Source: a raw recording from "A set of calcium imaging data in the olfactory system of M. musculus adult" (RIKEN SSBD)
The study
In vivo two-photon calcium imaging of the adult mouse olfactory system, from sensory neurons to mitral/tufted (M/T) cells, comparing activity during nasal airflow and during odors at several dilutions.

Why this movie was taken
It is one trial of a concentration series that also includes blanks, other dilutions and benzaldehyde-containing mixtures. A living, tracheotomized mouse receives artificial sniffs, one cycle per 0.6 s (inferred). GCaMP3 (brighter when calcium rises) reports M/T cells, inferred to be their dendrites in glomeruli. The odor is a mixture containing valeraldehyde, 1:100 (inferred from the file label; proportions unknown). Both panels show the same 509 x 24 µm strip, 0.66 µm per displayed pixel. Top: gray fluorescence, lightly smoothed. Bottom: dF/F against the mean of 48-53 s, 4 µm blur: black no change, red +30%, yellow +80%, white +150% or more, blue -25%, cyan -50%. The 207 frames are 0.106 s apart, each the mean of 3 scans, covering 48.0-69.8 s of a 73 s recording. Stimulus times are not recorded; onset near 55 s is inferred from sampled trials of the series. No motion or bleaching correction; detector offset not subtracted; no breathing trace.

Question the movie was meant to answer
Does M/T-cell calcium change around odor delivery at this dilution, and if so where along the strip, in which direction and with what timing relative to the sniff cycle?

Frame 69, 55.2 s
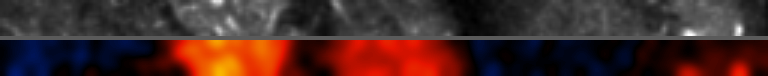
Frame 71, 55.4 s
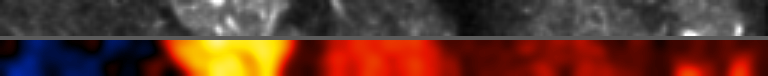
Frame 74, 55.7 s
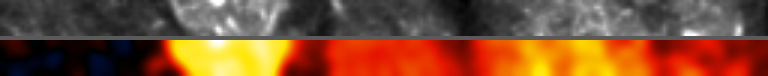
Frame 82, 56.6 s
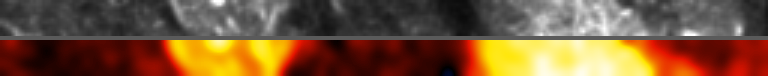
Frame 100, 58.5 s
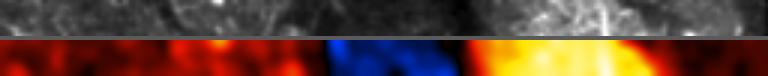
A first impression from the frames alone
One territory switches from odor-time excitation to lasting suppression and loses its sniff rhythm. Seen: M/T tufts here reach about 37% above baseline on the first two effective sniffs, are below baseline from 57.5 s, then hold at 17-21% below from about 61 s to the end with almost no sniff swing. In the blank the same tufts are excited during delivery, keep a rhythm of about 4% and end only about 8% low. Suppression starts while tufts beyond the gap are strongly active, but continues at least 5 s after they return to baseline. A rhythm lost together with the mean suggests that the airflow drive itself is removed or shunted. Inference: candidates are lasting lateral or feedback inhibition, silenced sensory axons, or both. A flat floor could also mean that calcium has dropped below the useful range of GCaMP3, hiding a remaining rhythm. The unsubtracted detector offset makes the true fractional fall larger than shown.

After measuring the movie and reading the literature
Strong odor leaves one glomerulus suppressed, nearly arrhythmic
In one trial with a strong odor mixture, the output-neuron dendrites of one region in a mouse's olfactory bulb were briefly excited, then fell below resting brightness and nearly stopped following the sniffs until the recording ended; one other strong mixture did this only during delivery, and the cause is untested.

Mitral/tufted dendrites here follow the sniffs even without added odor. In the territory between the first-excited glomerulus and the gap that rhythm is 15% peak-to-peak. The valeraldehyde-containing mixture at 1:100 drives it to +37%, then below baseline from 57.4 s and to -21% from 62.5 s to the end. The rhythm falls to 1.4-2.4%. It is not abolished: 1.9% remains against at most 0.64% at other frequencies, partly perhaps scattered light. The left strip swings 10.7% in the same frames, so sniffing continued. Three-scan averaging keeps 95% of the rhythm and cannot have produced this.

Persistence was seen in one of five movies. The switch during delivery was seen in both stronger trials, this one and benzaldehyde mixture 1:300, and in neither 1:8100 trial nor the blank. Those three do dip briefly after delivery, the deepest cycle mean being -15.5%. With one trial each and different mixtures, concentration cannot be separated from identity.

The cause was not tested: no sensory-input imaging, odor trace, drug or repeat exists. Loss of mean and rhythm together fits reduced excitatory drive, at the nose or in the bulb. Inhibition from the territory beyond the gap does not by itself explain persistence: it was more active in the trial that recovered, and was at baseline here while suppression continued. I first thought residual odor, seen as after-activity in the first territory, explained the duration. The test went against that clue: after delivery the first territory is more active at 1:300 (+67%) than here (+41%), yet there the suppressed territory is already recovering. Residual odor at its own receptors remains possible.

A GCaMP3 floor is a partial worry, because amplitude falls with mean and no other trial sits at -21%. At matched means of -11 to -8%, however, rhythm is 5.7-7.1% during strong odor and 8.1-11.9% in the other trials or after delivery (few cycles), so the mean alone does not set the rhythm. A local focus change is unlikely, given the sharp borders and brighter neighbours, but there is no reference channel.

Known work covers most of it. PMC11908152 reports that nearly half of M/T glomeruli increase then decrease with concentration; PMC8059884 links M/T suppression to reduced glutamate; PMC13066794 shows suppression of odor-excited glomeruli after odor. What is left is near-loss of the sniff rhythm lasting at least 8 s after delivery, in one trial. The territory beyond the gap loses its smaller rhythm too. The source paper could not be read and may plot this series. Needed: repeats, axon and dendrite calcium together, an odor trace and a longer washout.

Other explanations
1. Lateral or feedback inhibition in the bulb, 0.3. For: suppression starts with strong activity beyond the gap (2 of 2 strong trials). Against that territory as lasting source: N stays at -21% at 65-70 s when it is at or below baseline, and at Bz 1:300 it was more active (+136 vs +126%) yet N recovered. Sources outside the 24 µm strip, or a lasting inhibitory state, are untested.
2. GCaMP3 floor, sole cause 0.08, contributor 0.4. For: amplitude falls with the mean, and no other movie holds N at -21%, so there is no control at the same level. Against: at -11 to -8% the rhythm is 5.7% here and 7.1% at Bz 1:300 during delivery, but 8.1% in the blank, 10.3% at Bz 1:300 and 11.9% at Bz 1:8100 after delivery (overlapping windows, few cycles). Amplitude is therefore not fixed by mean. Depth relative to remaining gray signal also falls from 0.35 to 0.09, if black level is the offset.
3. Local focus shift or blood absorption, 0.05. Against: territory-shaped dimming, bright neighbours, kept structure, similar fall and reversal in Bz 1:300. No calcium-insensitive channel, so not excluded.
4. Bleaching, or stopped sniffing, 0.01 each: neighbours rise and the left strip keeps its rhythm.
5. Ordinary post-delivery rebound, made larger. For: all 3 non-strong trials also dip after delivery. Against: here and at Bz 1:300 suppression begins during delivery. Contributor 0.2.

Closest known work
Nearest: PMC11908152 (opened, passages; preprint): two-photon M/T glomerular calcium in awake mice; nearly half of glomeruli increase then decrease with concentration, and suppression grows with excitation. Same: N is excited by weak and suppressed by strong odor. Left over: near-loss of an existing sniff rhythm and its persistence after delivery, neither treated in the passages read.
PMC8059884 (opened, passages): M/T suppression is nearly always accompanied by reduced glutamate; biphasic glutamate responses in 3.5% of responding pairs. Same: suppression as withdrawn drive. Differs: 2-4 s odors, lasting rhythm loss not seen in the passages.
PMC13066794 (opened, passages): odor-excited M/T glomeruli are suppressed after odor, and odor-specific activity persists for tens of seconds. Differs: awake breathing; rhythm not addressed in the passages; here suppression starts during delivery.
PMC13116878 (opened, passages): airflow sustains basal glomerular activity. Differs: removed by nostril plug, not odor.
PMC7335155 (opened, passages): mixture antagonism in sensory neurons. Differs: input only.
PMC7378796 (opened, passages): sniff-locking of sensory and M/T signals. Differs: no odor-driven loss in the passages.
PMC4672005 (opened, passages): M/T spikes change with concentration and adaptation. Differs: no lasting suppression in the passages.

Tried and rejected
Rejected: global sniff stop; bleaching; lateral drift; proportional dimming of the rhythm (conditional on offset); rhythm fixed by mean alone; uniqueness to N; total loss of rhythm, since a small peak remains above off-frequency values.
Withdrawn after testing: that recovery at Bz 1:300 follows the decline of the first territory.
Inconclusive: dim-column control for the floor; neighbours explaining the residual rhythm, R2 0.45.
Display and averaging: averaging 3 scans passes 95% of the 1.67 Hz amplitude and acts equally on all territories, so cannot create the loss; the colour scale runs to -50%, so -21% is not clipped. The 4 µm blur can carry neighbour signal into N and may make part of the residual rhythm. Referencing to 48-53 s and keeping the offset understate the fall. The excerpt ends at 69.8 s, so duration is only a lower bound. The 24 µm strip hides outside sources.
Not run: last literature search (none left); absence from print is not claimed.

